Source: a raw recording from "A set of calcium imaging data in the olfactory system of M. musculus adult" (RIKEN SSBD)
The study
In vivo two-photon GCaMP imaging at several stages of the adult mouse olfactory system, comparing activity during nasal airflow and during odors at several dilutions.

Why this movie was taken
It is one trial of a concentration series (benzaldehyde and valeraldehyde mixtures, plus blanks) in a tracheotomized mouse, with artificial sniffing at one cycle per 0.6 s (inferred). The odor is a mixture containing benzaldehyde at 1:8100, read from the file label; proportions are unknown. GCaMP3 (brighter when calcium rises) is in mitral/tufted cells, inferred to be dendrites in glomeruli. Both panels show the same 509 x 24 µm strip, about 0.66 µm per displayed pixel. Top, gray: lightly smoothed fluorescence. Bottom: dF/F against the mean of 48-53 s, with 4 µm blur: black no change, red +30%, yellow +80%, white +150% or more, blue -25%, cyan -50%. Frames are 0.106 s apart, each the mean of 3 scans, covering 48.0-69.8 s of a 73 s recording. Stimulus time is not recorded; about 55 s is inferred from sampled trials of the series. No breathing trace, motion correction or bleaching correction; detector offset is not subtracted, and apparent changes may include movement. The trial was not chosen for what it shows.

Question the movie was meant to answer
Does fluorescence in the strip change around the inferred odor time or with the sniff cycle at this dilution, and if so where, when and in which direction?

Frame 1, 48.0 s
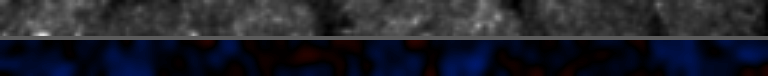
Mitral and tufted cells, the output neurons of the olfactory bulb, fill this strip with what are probably their apical dendritic tufts. Several mottled GCaMP3-bearing territories, tens of micrometres wide or more, are separated by darker gaps, as expected for glomeruli with unlabelled periglomerular cells, glia or vessels between them. In each glomerulus, axons of sensory neurons sharing one odorant receptor release glutamate onto these tufts, while local interneurons inhibit them, so calcium can rise or fall. Work in other preparations shows that airflow alone can drive many sensory neurons, which are mechanosensitive, giving mitral/tufted cells a sniff-locked rhythm even without odor. Tracheotomy lets the experimenter set that rhythm, and the trial asks whether a dilute aldehyde mixture adds to, suppresses or retimes it.

Now, about 7 s before the inferred odor time, the tufts are near their resting range. Several patches sit modestly below their 48–53 s mean, while a few small areas are slightly above it. This could be a low phase of the sniff cycle, but noise or slight movement would look similar in one frame. The brightest spot, possibly a process or cell rich in sensor, shows almost no relative change, so its brightness does not indicate a calcium rise.

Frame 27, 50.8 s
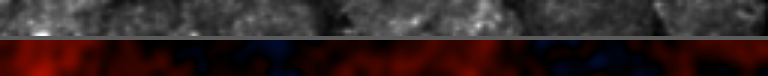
Mitral/tufted tufts in some glomeruli are already rising and falling together once per sniff, well before the inferred odor time. The territory at the left end and the bright, mottled one mid-strip crest together near 48.4, 49.0, 49.6, 50.2 and 50.8 s, with a low between each pair. The usual swing is small, about 8% either side of baseline at the left and 5% mid-strip; the last crest is the largest, about +13% and +7%. The dim territory just beyond the mottled one's right-hand gap does not follow and moves weakly the other way, by 2–3%, so a uniform brightness change is unlikely.

Five cycles about 0.6 s apart make sniff-locked drive the likely cause, although no breathing trace confirms it. Airflow-sensitive receptor neurons probably excite some glomeruli more than others. The glomerular borders barely shift, but small focus changes remain possible. The brightest spot now brightens with its surroundings, so it may share their rhythm.

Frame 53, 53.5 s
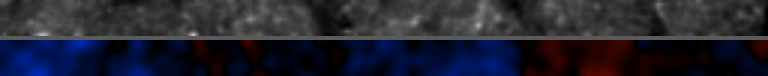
Mitral/tufted tufts in neighbouring glomeruli keep swinging in opposite directions with each sniff, still before the inferred odor time. The left-end and mottled mid-strip tufts crest near 51.4, 52.0, 52.6 and 53.2 s and are low near 51.7, 52.3, 52.9 and 53.5 s, the left end again reaching about +10% and -10%. The dim territory does the reverse, weakly: up by about 4% at 51.7 and 53.5 s, when its neighbours are low. The patch beside the left end crests slightly before the left-end tufts.

The steady 0.6 s spacing strengthens the case for sniff locking. In other work, mitral and tufted cells prefer different sniff phases (PMC7378796), partly because local inhibition delays some of them, and that could produce this opposition. Tissue moving through focus in time with the airflow could also give opposite signs, although the glomerular borders hardly shift and the fine structure inside each territory looks the same at crests and lows.

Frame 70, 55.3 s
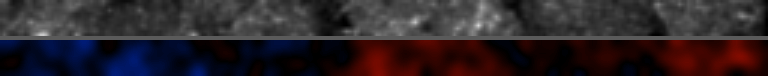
Sniff-locked drive paces the mitral/tufted tufts until 55.2 s, and then some glomeruli break step. The left-end and mottled mid-strip tufts fall and recover together, low at 53.5, 54.1, 54.7 and 55.2 s and high at 53.8, 54.4 and 55.0 s, keeping the 0.6 s spacing.

After the shared low at 55.2 s the mid-strip tufts jump from about -6% to +7% by 55.3 s, while the left end has hardly begun to recover. The right-end territory, at about -3%, rises to +9% in the same 0.1 s. Both steps are earlier and steeper than these territories' sniff-paced rises have been. Because this is close to the inferred odor time and glomerulus-selective, these tufts may be receiving their first odor-driven glutamate. One frame cannot settle it; an irregular sniff or focus shift could contribute, though the glomerular borders hold. The dim territory stays near baseline.

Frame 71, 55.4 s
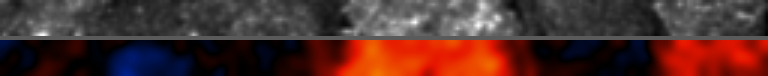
Mitral/tufted tufts in two separate territories now take up calcium steeply, making the break in rhythm at 55.3 s look like the start of a response. Within 0.1 s the mottled mid-strip tufts climb from about +7% to roughly +40%, several times their sniff-paced rises, and the right-end tufts reach about +25%. The same bright puncta intensify in place, and the dim territory between the two stays near baseline, so calcium entry is likelier than tissue movement.

The mid-strip rise fills a territory about 110 µm wide and stops near its borders, as expected if the tufts of one large glomerulus, or two adjoining ones, share input. Sensory axons carrying aldehyde-sensitive receptors are probably releasing glutamate there, driving synchronized depolarization. The left-end tufts merely return toward baseline, as their usual rhythm predicts, and a patch beside them remains low. The timing suits odor arrival, but without a stimulus record an unusually strong sniff cannot be excluded.

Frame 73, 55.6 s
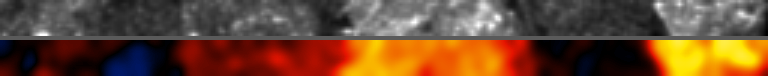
Mitral/tufted tufts now differ in timing as well as strength, as odor responses in glomeruli fed by different receptors would. The mid-strip tufts climb to about +58% by 55.5 s and then level off, while the right-end tufts, which started weaker, keep loading calcium and overtake them at roughly +75% by 55.6 s. A third territory, just left of the mid-strip gap, joins at 55.5 s and reaches about +15%.

Receptor neurons with different affinities for the mixture's components probably recruit their glomeruli at different moments, and local inhibition may be capping the mid-strip rise, although GCaMP3 blurs such timing. The third territory showed almost no sniff ripple before, so even this small rise is probably odor-driven rather than a sniff-paced peak. The left-end tufts rise to about +5%, close to a usual crest, but the patch beside them stays slightly below baseline where its crest was due, so it may be losing airflow drive or be inhibited. The dim territory's near-constant signal and steady borders still argue against movement, making an unusually strong sniff less likely but not excluded.

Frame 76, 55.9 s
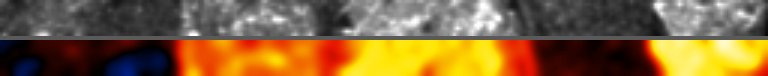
Mitral/tufted tufts in three territories now carry a clear calcium response, and it seems to arrive in pulses. The mid-strip tufts dip to about +45% at 55.7 s, then climb to roughly +80% by 55.9 s, so the levelling I attributed to a possible inhibitory cap looks more like the crest of a first pulse. The new climb comes about one inferred cycle after the 55.3–55.4 s onset, suggesting a second odor-laden sniff. It arrives well ahead of the next crest the pre-odor rhythm predicts, so odor may be advancing the phase of these tufts; two pulses cannot prove it.

The third territory rises from about +25% to +50%, far beyond its pre-odor ripple, and its gain while mid-strip dips argues against spillover light. The right-end tufts keep accumulating calcium, to about +100%, without a clear dip, probably from more sustained input. The patch beside the left-end tufts stays modestly below baseline without its usual ripple, compatible with weaker input or lateral inhibition.

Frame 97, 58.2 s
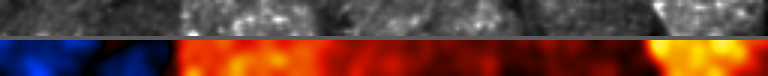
Mitral/tufted tufts in the mid-strip and third territories now pulse with every cycle, as odor-laden sniffs arriving 0.6 s apart would make them do. The mid-strip crests shrink, about +79% at 56.0 s, +67% at 56.6 s, +56% at 57.2 s and +45% at 57.8 s, with lows from +42% down to +17% at 58.2 s, so its drive is probably adapting or being inhibited. The third territory follows in step and declines less, from about +80% at 56.7 s to +65% at 57.9 s. Mid-strip crests fall about a quarter cycle, 0.15 s, before the pre-odor rhythm predicts; in other work mitral cells advance their firing in the sniff cycle when odor excites them (PMC7378796). The right-end tufts instead peak near +118% at 56.3 s and sink fairly smoothly to +60%.

The left-end tufts lose most of their own rhythm, from swings of about 16% to about 5%, and the patch beside them is similarly damped. From 57.1 s the left end also sinks below baseline, to about -12%. Lateral inhibition could do both, but so could weaker receptor input: in other mice, suppressed mitral/tufted calcium was nearly always matched by suppressed glutamate release (PMC8059884). Slow drift remains possible for the sinking level. The dim territory now bumps up by about 10% midway between some mid-strip crests.

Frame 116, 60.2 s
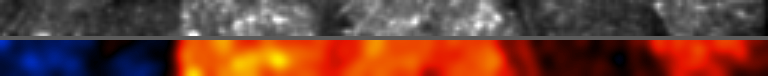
Mitral/tufted tufts in the mid-strip and third territories keep pulsing together once per sniff, while the right-end tufts relax smoothly. Both pulsing territories crest at about 58.5, 59.0, 59.6 and 60.2 s, near +40–46% mid-strip and +54–62% in the third, and fall to about +14–20% and +35–41% between. The mid-strip crests barely decline, so the early adaptation has given way to steady input with each sniff. They still come about a quarter cycle ahead of the pre-odor phase, which strengthens the case for sniff-locked glutamate input with advanced timing.

The right-end tufts drop steadily from about +60% to +27%, with little ripple. Because the same sensor follows pulses nearby, their input is probably less phasic and fading, through receptor adaptation, inhibition or odor clearance. The left-end tufts stay about 7–16% below baseline with a small remaining ripple, consistent with weaker input, lateral inhibition or drift.

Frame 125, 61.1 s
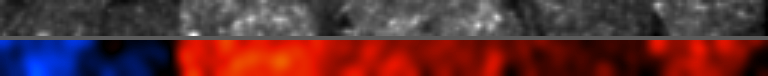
Mitral/tufted tufts in the mid-strip and third territories complete one full cycle together, troughing at 60.5 and 61.1 s with crests at 60.2 and 60.8 s. This keeps the 0.6 s period and makes sniff-locked glutamate input likelier. Each cycle carries the mid-strip tufts from about +45% to +20% and the third from about +54% to +35%, with equal crests, so neither loses response here; the lower final values are a trough.

The rise to the 60.8 s crest takes about 0.2 s and the fall afterwards about 0.3 s, as expected if brief calcium entry is followed by slower sensor decay. An oblique process stands out mid-strip in the troughs, probably a dendrite whose calcium pulses less than its neighbours', although a small focus change could also reveal it.

The right-end tufts ripple less and sag only slightly. The left-end tufts stay about 10–17% below baseline throughout the cycle, which favours sustained suppression over sampling of troughs, though drift remains possible.

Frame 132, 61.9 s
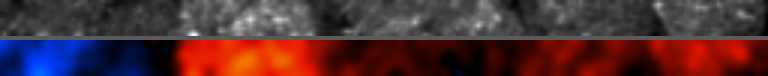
Mitral/tufted tufts in the mid-strip and third territories take one more shared pulse, but mid-strip calcium then keeps falling nearly to baseline. Both crest at 61.3–61.4 s, near +45% and +53%; mid-strip then slides to about +6% by 61.9 s, past the moment when the previous rhythm would have turned it upward, while the third stays near +35%. Mid-strip input is therefore still strong at this crest but fails to be renewed, probably because odor drive is ending or inhibition is cutting it off. The decline over about 0.5 s is no faster than the usual fall after a crest, so lapsed input is enough to explain it.

The right-end tufts now ripple, falling from about +20% to +7% by 61.7 s and recovering to +19%, and the dim territory again rises as mid-strip falls. A returning airflow rhythm at the right end would also fit weaker odor drive. The left-end tufts lighten near 61.4 s but remain mostly below baseline, so suppression there still appears sniff-modulated.

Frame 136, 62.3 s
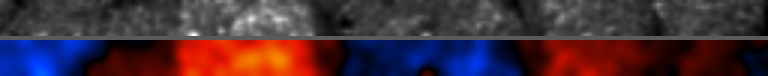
Mid-strip mitral/tufted tufts lose their remaining odor calcium and go below their pre-odor level, while the third territory stays loaded. Mid-strip falls from about +6% at 61.9 s to roughly -10% by 62.3 s, and its puncta dim in place. No crest has appeared since 61.4 s, although the odor-period rhythm predicted one near 62.0 s and the pre-odor rhythm one near 62.2 s. At least one pulse therefore seems to have been skipped.

Airflow drive may well continue: the tufts between the left-end low and the third territory rise to about +13% by 62.2 s, their largest sniff-like rise so far, and the third holds near +37%. Lost odor input plus lingering inhibition, or intrinsic after-hyperpolarization, could explain the undershoot; odor may be clearing, but its offset is unknown. The right-end tufts fall from about +20% to +5% while the dim territory dips and recovers. These mixed directions argue against uniform bleaching, though not local focus change.

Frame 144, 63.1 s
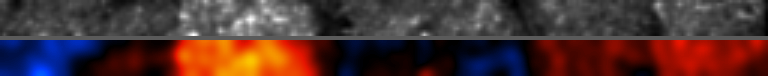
Mitral/tufted tufts mid-strip resume a small sniff-paced rhythm around their pre-odor level. They trough near -12% at 62.4 s, regain baseline by 62.7 s, dip to about -7% at 63.0 s and recover by 63.1 s. The 0.6 s between troughs, and a crest at the pre-odor phase, suggest that ordinary airflow drive has replaced the odor-advanced pulses. The left-end tufts and the patch beside them follow in step; the left end is still below baseline, whereas the patch rides above it, reaching about +15%.

The right-end tufts crest slightly earlier, at 62.5 s, and rise again by 63.1 s, while the dim territory again swings roughly opposite to mid-strip. This phase diversity fits differing input and inhibition, though airflow-timed focus change could contribute.

The third territory instead climbs gently, from about +39% to +47%, with little ripple. Its receptor neurons may still be releasing glutamate continuously, or its tufts may sustain their own depolarization; lingering GCaMP3 signal alone would fall.

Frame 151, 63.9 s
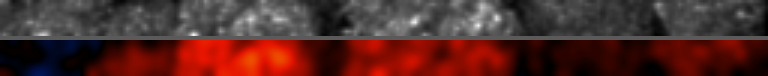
Ordinary airflow drive now seems to pace most mitral/tufted tufts again, while the third territory finally unloads its late calcium. The left-end and mid-strip tufts share a full cycle, low near 63.1 and 63.6 s and high at 63.3 and 63.9 s, close to their projected pre-odor phase. Mid-strip calcium swings from about baseline to +13–19%, strengthening the reading that airflow has replaced the odor-advanced pulses. The dim territory does the reverse, and the right-end tufts peak earlier than mid-strip, so glomeruli keep different phases.

The third territory falls with little ripple from about +47% to +28%, so its gentle climb did not mark lasting excitation. The fall looks slower than GCaMP3 decay alone, so glutamate input or self-sustained depolarization is probably waning.

The left-end tufts now reach baseline at each crest, and their full-sized rhythm is returning, so whatever suppressed them may be easing. Their bright spot dims at each low; lying at the strip's edge, it could also be moving with the airflow.

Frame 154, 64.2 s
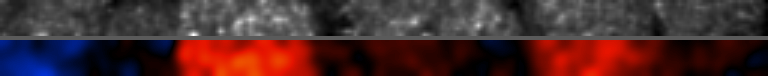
Mitral/tufted tufts in the formerly dim territory now make their strongest calcium rise so far, while mid-strip tufts fall in their usual opposition. The dim territory climbs from about +4% at 63.9 s through +15% at 64.1 s to roughly +22% at 64.2 s. Mid-strip calcium meanwhile drops from about +19% to +4%, and the left-end tufts from near -2% to -11%.

The phase is familiar but the size is new, so airflow drive may be meeting less inhibition after the odor response. A late input or rebound is also possible. The rise ends at the right-hand gap, and faint puncta brighten within a steady outline, favouring calcium entry; local focus change, or an effect exaggerated by low baseline fluorescence, remains possible.

The third territory dips to about +24%, then regains +31%, so its unloading pauses. It now rises with the dim territory and against mid-strip, with which it pulsed during the odor response, so it has probably come under different timing.

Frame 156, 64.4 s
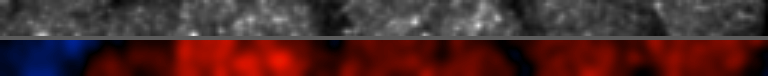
Mitral/tufted tufts pass through the turn of a sniff cycle, and the formerly dim territory's large calcium rise proves brief. It falls from about +22% at 64.2 s to +11% by 64.4 s, so a sustained late input is unlikely; one sniff-paced crest, perhaps enlarged by weaker inhibition, fits better. Losing half in 0.2 s is compatible with the sensor, since GCaMP3 signals decay in roughly 0.2 s in heart cells (PMC4630588), so calcium clearance can explain it without movement.

Mid-strip tufts reach their low near 64.3 s and climb to about +11%, while the left-end tufts also turn upward but stay near -7%. Lows near 63.1, 63.7 and 64.3 s keep the 0.6 s spacing, supporting resumed airflow drive. The right-end tufts rise a frame earlier, to about +12%, again leading mid-strip, probably through different input timing or inhibition.

The third territory falls from about +31% to +20% alongside the dim one, so its residual calcium still pulses opposite to mid-strip while the overall level wanes.

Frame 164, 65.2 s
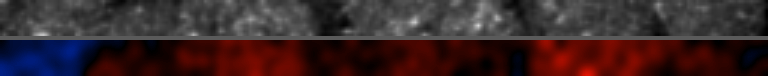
Airflow drive keeps mitral/tufted tufts cycling in a staggered order, and the formerly dim territory's large rise proves recurrent. It crests again near +22% at 64.8 s, 0.6 s after 64.2 s. Right-end tufts follow near +17% at 64.9 s, then mid-strip at about 65.1 s, its next crest after 64.5 s. Mid-strip and left-end tufts bottom out at 64.8–64.9 s. Differences in input timing and local inhibition probably set this order, and weaker inhibition after the odor could still be enlarging the dim territory's swing.

The third territory holds about +18–23% until 64.9 s, then drops to about +12% by 65.1 s and +10% by 65.2 s, its lowest since odor onset, suggesting its late excitation is ending. This fall takes about 0.2–0.3 s, as lapsed input followed by sensor decay would. The left-end edge spot again dims at the trough together with the tufts around it, so some airflow-timed movement at the strip's edge cannot be excluded.

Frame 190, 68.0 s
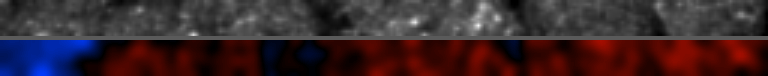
Airflow drive still seems to pace the mitral/tufted tufts, with little odor response left. Mid-strip tufts trough at about -4% near 66.0 and 66.6 s and crest near +10–12% at 66.9, 67.5 and 68.0 s. The formerly dim territory does the opposite, cresting near +18–20% at each mid-strip trough, about as high as at 64.2 and 64.8 s, and halving in between. Right-end tufts crest at about +12–17% near 66.1, 66.7, 67.4 and 68.0 s, again leading mid-strip. All this keeps the earlier staggered 0.6 s order.

The third territory wanes from about +12% to +5% or less, so its late excitation is nearly over; its small remaining ripple sides with the dim territory.

The left-end tufts stay low throughout, reaching about -20% at troughs and staying below baseline even at crests, so I concluded too readily that their suppression was easing. Lasting suppression or slow focus drift could both explain this. Their edge spot dims along with them, while another edge spot inside mid-strip stays bright through crests and troughs alike; that spot does not follow the sniff, so it points to slow local change rather than airflow-timed movement.

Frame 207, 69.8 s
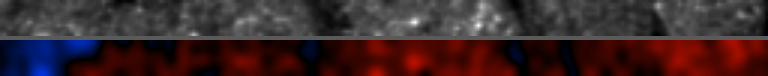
Airflow drive still paces the mitral/tufted tufts as the recording ends, while the odor response has shrunk below the size of the sniff rhythm. The right-end tufts reach about +11–14% near 68.0, 68.6, 69.2 and 69.8 s and fall to baseline between, matching the 0.6 s cycle; mid-strip, also cresting near +11–14%, and the patch beside the left end swing broadly with them. The formerly dim territory peaks oppositely, near +14–15%, as before, probably through different input timing and inhibition.

The third territory averages only about +4%, and sides with the dim one at 68.3 and 69.0 s, so its late excitation is essentially spent.

The left-end tufts remain below baseline at both phases, at about -15 to -18% in troughs and -3 to -8% at crests. A blank trial in the same mouse shows no such lasting fall there, while three odor trials do show one, so suppression linked to odor is likelier than simple drift, though local drift is not excluded. A hooked process at the right end brightens at crests without changing shape much, as calcium entry would make it do; the larger, territory-specific rises after 55.3 s remain the best evidence of odor input.

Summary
Mitral and tufted cells gather receptor-neuron input in glomeruli, where airflow, odor and local inhibition together set their calcium. From 48 to 55 s, left-end and mid-strip tufts rose and fell by about 8% and 5% around baseline every 0.6 s, consistent with the sniff cycle, while the dim territory right of mid-strip weakly did the reverse. From 55.3 s, mid-strip and right-end tufts loaded calcium steeply, and the third territory, left of the mid-strip gap, joined by 55.5 s. Right-end tufts passed +110% by 56.3 s, then declined fairly smoothly. Mid-strip and third-territory tufts pulsed together every 0.6 s until 61.4 s, the mid-strip crests coming about a quarter cycle (0.15 s) earlier than before odor, probably because odor-driven glutamate arrived sooner in each sniff. Meanwhile the left-end tufts and the patch beside them lost most of their own sniff ripple. Mid-strip then skipped a pulse, undershot to -12% at 62.4 s and resumed its earlier rhythm, while the third territory stayed raised until about 65 s. Left-end tufts sat mostly below baseline from 57.1 s, probably through odor-linked loss of drive or inhibition. By 69.8 s mainly the staggered sniff rhythm remained.

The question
Yes for both parts, with limits. Fluorescence clearly changes near the inferred odor time: it rises from 55.3 s in three territories, as at 55.6 s, while the dim territory stays near baseline at first. In a blank trial of the same mouse the mid-strip and third territories stay within about 11% of baseline and no territory exceeds +20%, so odor is the likely cause. The left end goes the other way, as at 61.1 s; the blank shows no such lasting fall, though drift is not excluded. A sniff-period rhythm is directly visible throughout, before, during and after the response, with a period close to 0.6 s. Its direction differs between glomeruli at the same moment. Sniff-timed sideways movement is tiny and the fine structure of each territory is nearly the same at crests and troughs, so movement probably adds little. Without stimulus or breathing records, odor timing and true sniff phase remain inferred. One trial cannot show concentration dependence.

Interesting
1. Mid-strip crests moved about a quarter cycle earlier during the response and returned close to their old phase afterward. Odor may retime output as well as strengthen it, as described for mitral cells elsewhere (PMC7378796). Fairly sure of the shift, because the patch beside the left end nearly kept its phase throughout and the blank shows no such shift. Recording the airflow and repeating each dilution would test it.

2. The three responding glomeruli had different time courses: right-end tufts smooth and fading, mid-strip ending in an undershoot, the third lingering until about 65 s. Input adaptation, inhibition or self-sustained dendritic depolarization could differ between them. Fairly sure of the difference, unsure of the cause. Imaging glutamate or receptor-axon calcium in the same glomeruli, with each aldehyde alone, would separate these.

3. The left end and its neighbouring patch lost most of their sniff rhythm during the response, and the dim territory, opposed to mid-strip, swung more strongly late, to about +20% at 64.2–66.6 s. Neither happened in the blank under the same artificial sniffing, so both probably follow from odor. Lateral inhibition and weaker inhibition after odor are possible, but so is altered receptor input, which matched most mitral/tufted suppression in other mice (PMC8059884). Moderate confidence, from one trial and one blank. Imaging glutamate on the same tufts, with and without blocking local inhibition, would test it.

